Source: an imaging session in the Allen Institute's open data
# Held down by pictures: VIP interneurons in a mouse that ran instead of working

This mouse had been trained to lick for water whenever a picture changed. In the hour-long task recorded here it let all 354 changes pass, earned nothing, and ran about 780 metres. The session therefore shows what one class of inhibitory neuron in visual cortex, the VIP cell, does in an animal that is awake and active but not performing its task.

The pictures kept most of these cells nearly silent. Each flash pushed them down, and they crept back up in the grey interval that followed. Some pictures suppressed them more than others, and the cells largely agreed on which. When the picture changed, deeper suppression took hold within two flashes but needed six or more to lift. When the hour of flashes ended, the cells produced their largest surge of the session, beginning while the mouse stood still.

## The cells and the experiment

VIP cells are named for the vasoactive intestinal peptide they contain. Other work has shown that they mainly inhibit somatostatin (SST) interneurons, which in turn inhibit the excitatory pyramidal cells. An active VIP cell thus tends to loosen a brake on the local circuit. SST cells inhibit VIP cells in return, and the two prefer opposite conditions. High-contrast patterns drive SST cells and suppress VIP cells, whereas faint patterns and running favour VIP cells (Millman et al., 2020, eLife). Acetylcholine from the basal forebrain also excites VIP cells (Alitto and Dan, 2013, Frontiers in Systems Neuroscience).

The Allen Institute imaged 17 VIP cells (one may be a branch of its neighbour) in layer 2/3 of primary visual cortex, 175 µm deep, in a 145-day-old male mouse. The cells carried the calcium indicator GCaMP6f. Activity is given as ΔF/F, the percentage rise in fluorescence above a cell's resting level, and differences are in percentage points. Noise alone gives a reading of about 2%.

For an hour, one of eight natural images flashed for a quarter of a second, with half a second of grey between flashes. Each image repeated about a dozen times before another replaced it, and 4% of flashes were left out. Five minutes of grey screen came before and after, and ten passes of a 30-second film closed the session. These were not the images the mouse had trained on, but it had seen them in four earlier sessions.

The mouse licked in only seven brief bouts during the hour and ran for 62% of it. It slowed by about 2 cm/s after changes, too slight and variable an effect to show that it noticed them.

## Pictures suppress the cells, and none excites them

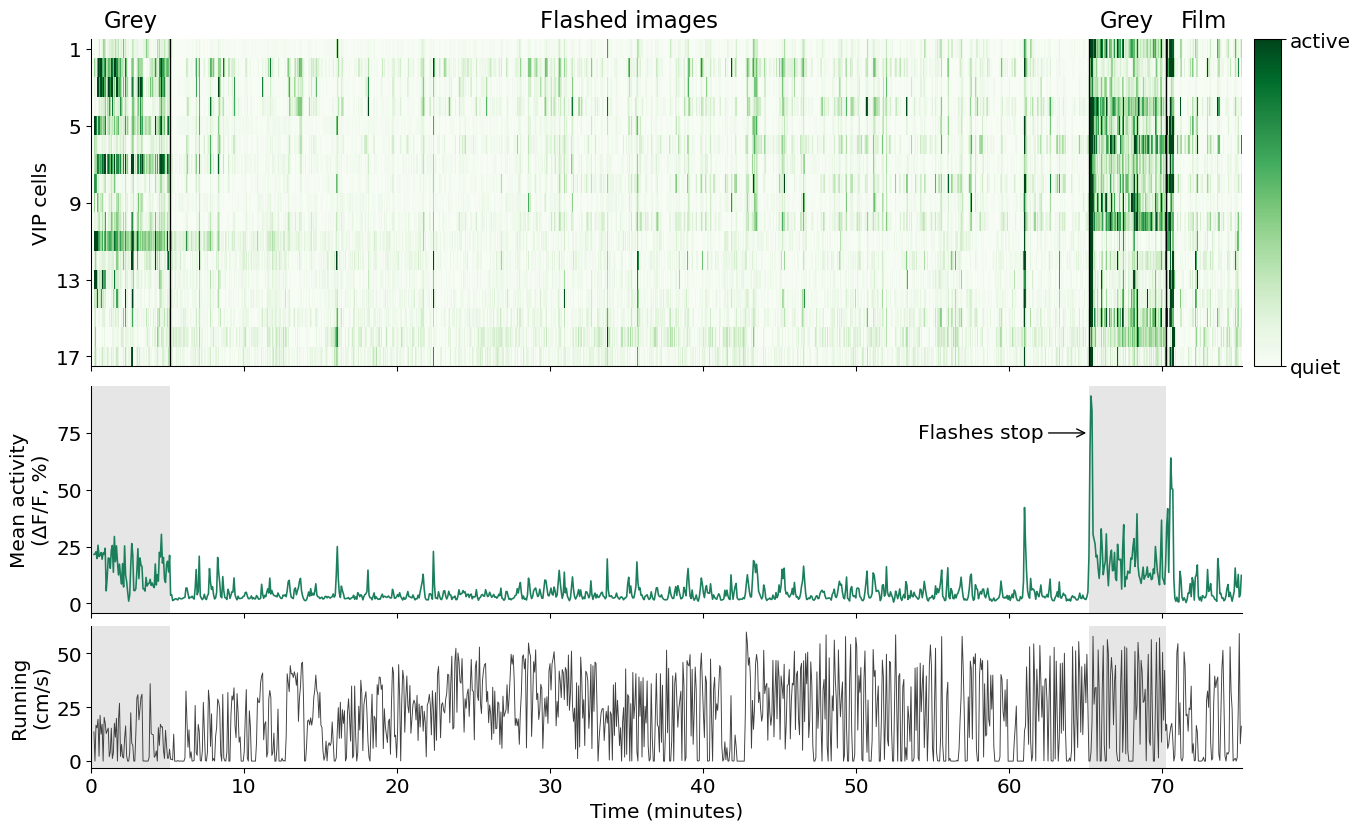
The figure shows each cell, their average and the running speed across the session. The cells averaged 15% on the first grey screen and 4.3% during the flashes. On the second grey screen they returned to 17%, leaving aside the first half minute. Detected calcium events fell from 11 per cell per minute to 1.3, then recovered to 6.6. A few bright cells weigh heavily in these averages, but 16 of the 17 were less active during the flashes than in either grey period.

Some cells dimmed by up to a third over the session, but the recovery rules out fading as the cause of the drop. Running does not explain it either. With the mouse still, the three periods gave 13%, 3% and 20%. With the mouse running, they gave 17%, 5% and 15%.

The same suppression shaped the cycle of flash and gap. Activity peaked about 60 ms after an image appeared, then fell, reliably so in 15 cells, or 11 under the strictest allowance for glow from surrounding tissue. It reached its low point about 200 ms after the image went off and climbed until the next one. Of the 136 pairings of a cell with an image, none showed clear excitation, whether the image was repeating or had just changed.

This is notable for images so recently introduced. In this task, novel images excite VIP cells, whereas long-familiar images suppress them and leave ramps in the gaps (Garrett et al., 2020, eLife). By their fifth session with these images, the cells here behaved in the familiar way. Four sessions may suffice to wear off novelty, or excitation by newer images may need an animal that cares about them. One session cannot separate the two. A likely source of the suppression is image-driven inhibition from SST cells, which were not recorded.

## A missing flash lets the climb continue

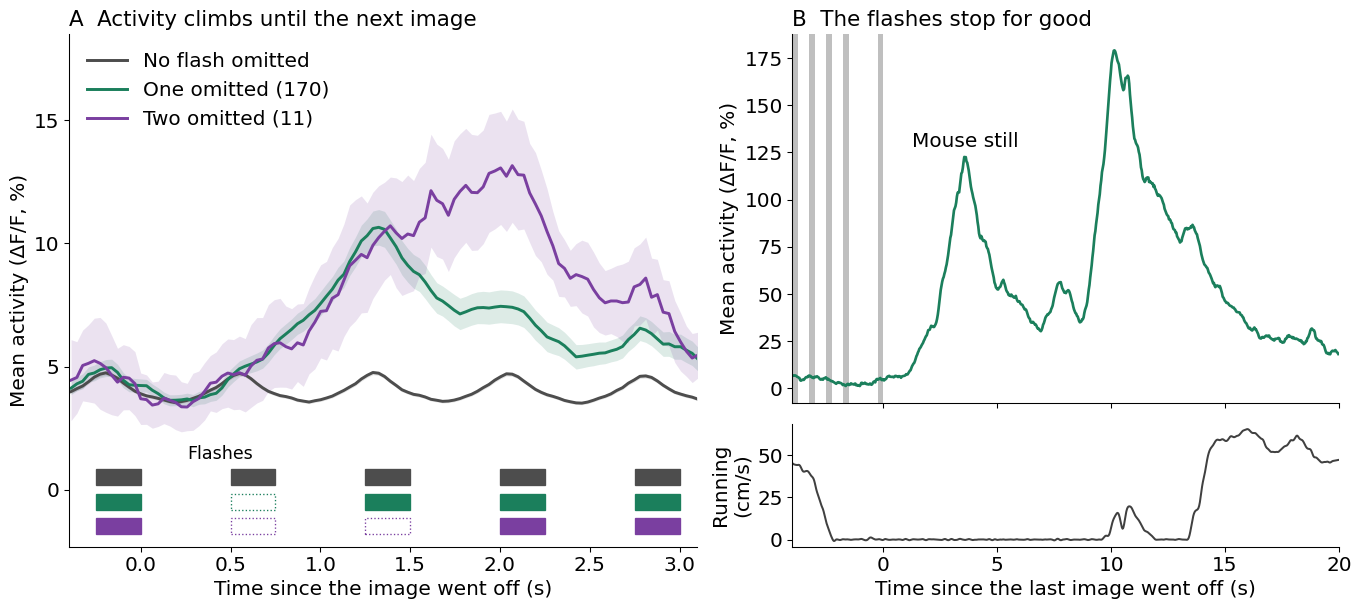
When a flash was omitted, activity kept rising, by 5.3 points on average over 170 single omissions (95% interval 4.4 to 6.3; panel A, where shading is the standard error). All 17 cells took part, and 12 still did so under the strictest allowance for surrounding glow. Three cells supplied 56% of the rise. It needed no running, measuring 4.2 points with the wheel still and 5.4 with the mouse running.

Such a signal could be an alarm that an expected picture has failed to come. Its timing suggests something simpler. The climb began before the flash was due and showed no clear break at that moment. Its slope was 5.5 points per second around the due time, 7.5 just afterwards and 10.7 later still. It stopped when a real image arrived.

On 11 occasions two flashes in a row were left out. On average the cells then stayed up through the second missing flash and reached about 13%, falling only when the picture returned. Electrical recordings in this task likewise find that visual cortical neurons ramp through an omission without interruption (Nitzan and Buzsáki, 2025, Science Advances). Recovery from the last flash's inhibition would account for this, although in a trained mouse so would mounting anticipation of the next flash. Either way, the climb needed neither licking nor reward on the day.

Simple recovery does not account for the end of the hour (panel B). For the first 1.25 seconds after the last image, the cells followed the course of an ordinary omission and reached 11%. They then shot up to 123% at 3.6 seconds, with the wheel motionless. That is about seven times their later level on the same grey screen. A second wave reached 179% at ten seconds, as the mouse stirred. Across the two waves, 14 cells exceeded anything they had done in the preceding hour.

This happened once, so its cause is a guess. An hour of inhibition may have left the cells primed to rebound. Alternatively, a pause longer than any in the preceding hour may have aroused the animal and released acetylcholine.

## Each picture leaves its own depth of suppression

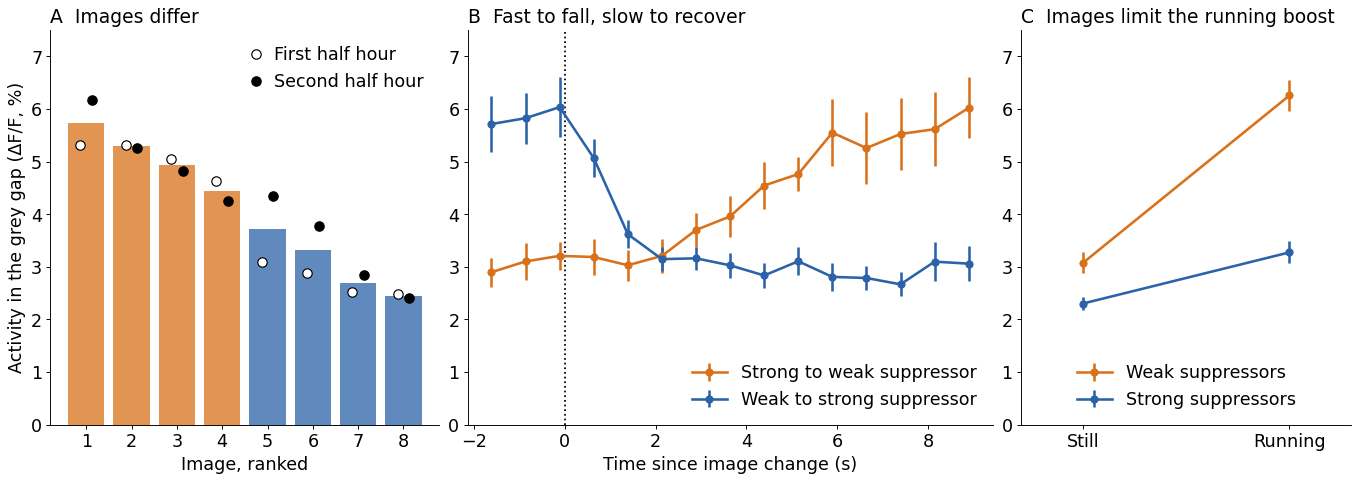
The screen between flashes was always the same grey, yet the cells' activity there depended on which image had just been shown (panel A). Once an image had repeated a few times, activity late in the gap ranged from 5.7% for the most permissive image to under 2.5% for the most suppressive, close to the noise floor. The ranking held from the first half hour to the second (correlation 0.89). The images form a continuum, all far below the level on a lasting grey screen, but it is convenient to call the top four weak suppressors and the bottom four strong suppressors.

Ten of the 17 cells distinguished among the images, and they mostly agreed. The median correlation between the image profiles of any two of them was 0.71. All ten were more active with the weak suppressors, though three cells supplied about 60% of the difference. The difference carried into omissions, where activity rose by 6.5 points after a weak suppressor and by 3.5 after a strong one. The size of the omission signal thus depends on what came before the gap.

Running speed was similar for the two groups of images, at 23 and 21 cm/s, and a smaller difference in activity remained when the mouse was still. A little light from the screen did reach the microscope, nudging the reading up during some images and down during others. These shifts ended with the flash, however, and were unrelated to the ranking (correlation 0.02).

Agreement among the cells points to a shared input. A plausible guess is that nearby SST cells pool the contrast in this patch of the visual field, and that some pictures place more contrast there than others. The pictures themselves were not available to test this.

## After a change, suppression arrives quickly and lifts slowly

A change of image, the event the mouse had been trained to report, on average pushed the cells further down. By the second flash of the new image, activity in the gap had fallen from 4.5% to 3.3%. Eight cells fell reliably and none rose. Comparable moments without a change produced no drop. Slowing explains little of it, since a drop of about one point remained when the mouse ran at a steady speed.

The two directions of change ran on different clocks (panel B). When a strong suppressor replaced a weak one, the cells were more than halfway down by the second flash, at 1.4 seconds. When a weak suppressor replaced a strong one, nothing happened for three flashes. The cells passed halfway only at the sixth, at 4.4 seconds (95% interval four to eight flashes), and needed about eight flashes to approach their new level. This build-up appeared in both half hours, though it was weaker and more variable in the second. The quick fall shows that the indicator could have followed a faster rise. Nor were the cells simply counting down to the next change, since they did not build up under strong suppressors as a group.

VIP cells are known to grow more active over seconds of steady stimulation, while most SST cells fade (Heintz et al., 2022, Nature Communications). That suggests a mechanism. Each new image may recruit fresh, unadapted inhibition, with only the weaker images adapting enough to let VIP cells escape. In keeping with this, a change between two weak suppressors also produced a dip, of about one point, though that estimate is rough.

One result does not fit. Fading inhibition predicts a larger omission signal after more repeats, and no such growth appeared. Part of the delay could instead arise because cells held well below their firing threshold recover unseen at first.

## Running helps only as far as the picture allows

VIP cells are well known for being active during running. Here nine of the 17 were reliably more active when the mouse ran during the flashes, but the image set the size of the boost (panel C above). Running added 3.2 points under weak suppressors and only 1.0 under strong ones. A running mouse viewing a strong suppressor had about as little VIP activity as a still mouse viewing a weak one. Running may supply excitation that must first overcome visual inhibition to bring a cell to threshold. It may equally multiply whatever activity the picture leaves, since calcium events became roughly three to four times as frequent with running under both groups of images.

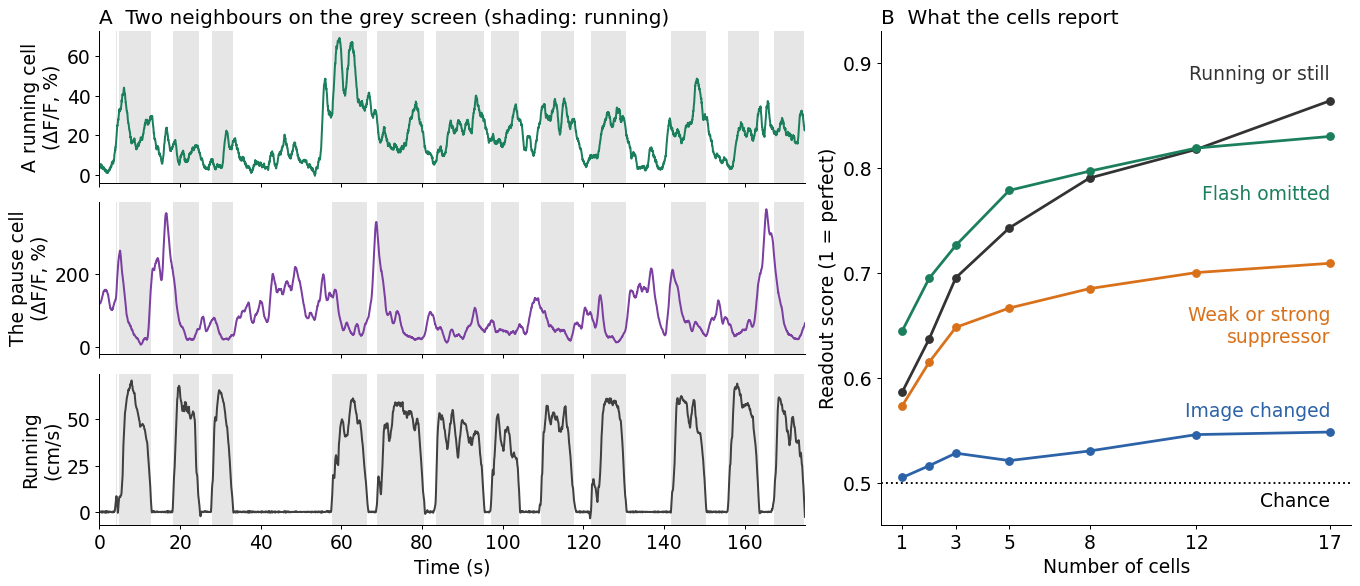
The grey screen revealed that the cells do not all treat running alike (panel A). Two cells favoured running in both grey periods and during the flashes. Another, one of the two most active in the field, did the opposite on grey. It averaged 48% during pauses against 23% during running in the first grey period, and 145% against 70% in the second. During the flashes it was held near 10% and showed no preference. This pause cell also had the largest omission response, so the strongest omission signal came from a cell that running did not excite.

Three cells that favoured running during the flashes switched to preferring pauses in the second grey period. The population average then ran against the usual rule, at 20% when still and 15% when running, mostly because of the pause cell. That cell may belong to a different VIP subtype, but the switch suggests that a preference for running is not a fixed trait. The cells may follow some form of alertness that can peak between runs. No pupil record was available to check.

## Omission activity resembles spontaneous activity

On the plain grey screen, the cells sometimes rose together in bursts, meaning that at least nine climbed sharply within about half a second. Independent cells would almost never do this. Bursts came 1.4 times a minute on grey and 0.2 times a minute during the flashes, although shared glow from surrounding tissue may inflate these counts up to twofold.

Of the dozen or so bursts during the flashes, half or more came just after an omission, in windows covering only 7% of the hour. With a looser threshold of five cells, about a third of some 60 did. Yet most omissions set off no burst, and the typical one sharply recruited a single cell. An omission seems to open a window in which the network may burst, without compelling it to.

The cells also kept their partners. Pairs that fluctuated together on grey tended to do so during the flashes (the two patterns correlated at 0.55) and from one omission to the next (0.45). The cells that gained most from a grey screen gained most from an omission (rank correlation 0.85), although this weakens to an uncertain 0.47 once each cell is scaled to its own range. Omission activity looks like a brief return of spontaneous activity, perhaps carried by the same shared inputs.

The cells could also escape suppression with pictures on the screen. At minute 61, as the mouse began to walk just when a flash was omitted, they averaged 45% for five seconds, straight through seven flashes. The longest escape came with the film. During its first pass the cells averaged 40%, against 5.4% over the next nine, and every cell was more active on that pass than on any other. Identical frames therefore accompanied very different activity. The mouse walked slowly and irregularly for that half minute, but similar speeds in later passes came with only 7%, so speed is not the explanation. A passing state of alertness may override visual inhibition, or the day's first sight of the film may have excited the cells as novel images do.

## A few cells report a gap, but all 17 barely report a change

Panel B of the last figure shows how well the cells distinguish single events, tested on separate stretches of the session, on a scale where 0.5 is chance and 1 is perfect. For an omitted flash, one randomly chosen cell scored 0.65, five scored 0.78 and all 17 scored 0.83. The three strongest responders alone matched the full group. Information about running was spread more widely, with scores of 0.59 for one cell, 0.74 for five and 0.86 for all.

The cells said less about the pictures. Once an image had repeated a few times, a single grey gap told weak from strong suppressors with a score of 0.71. It identified which of the eight images had just been shown 25% of the time, twice the chance rate. An image change scored only 0.55 in the first flash and gap, the time within which the mouse would have had to lick.

In this one mouse, then, VIP activity depended on how long ago a picture had appeared, how suppressive that picture was, and whether the animal ran. Together these predicted only about a sixth of the moment-to-moment variation in the cells' average during the flashes, so much of what drives them went unmeasured. If these cells disinhibit pyramidal cells as they do in other experiments, they would raise cortical sensitivity when the view is empty or has grown stale, and withdraw that help within a second or two of the picture changing.

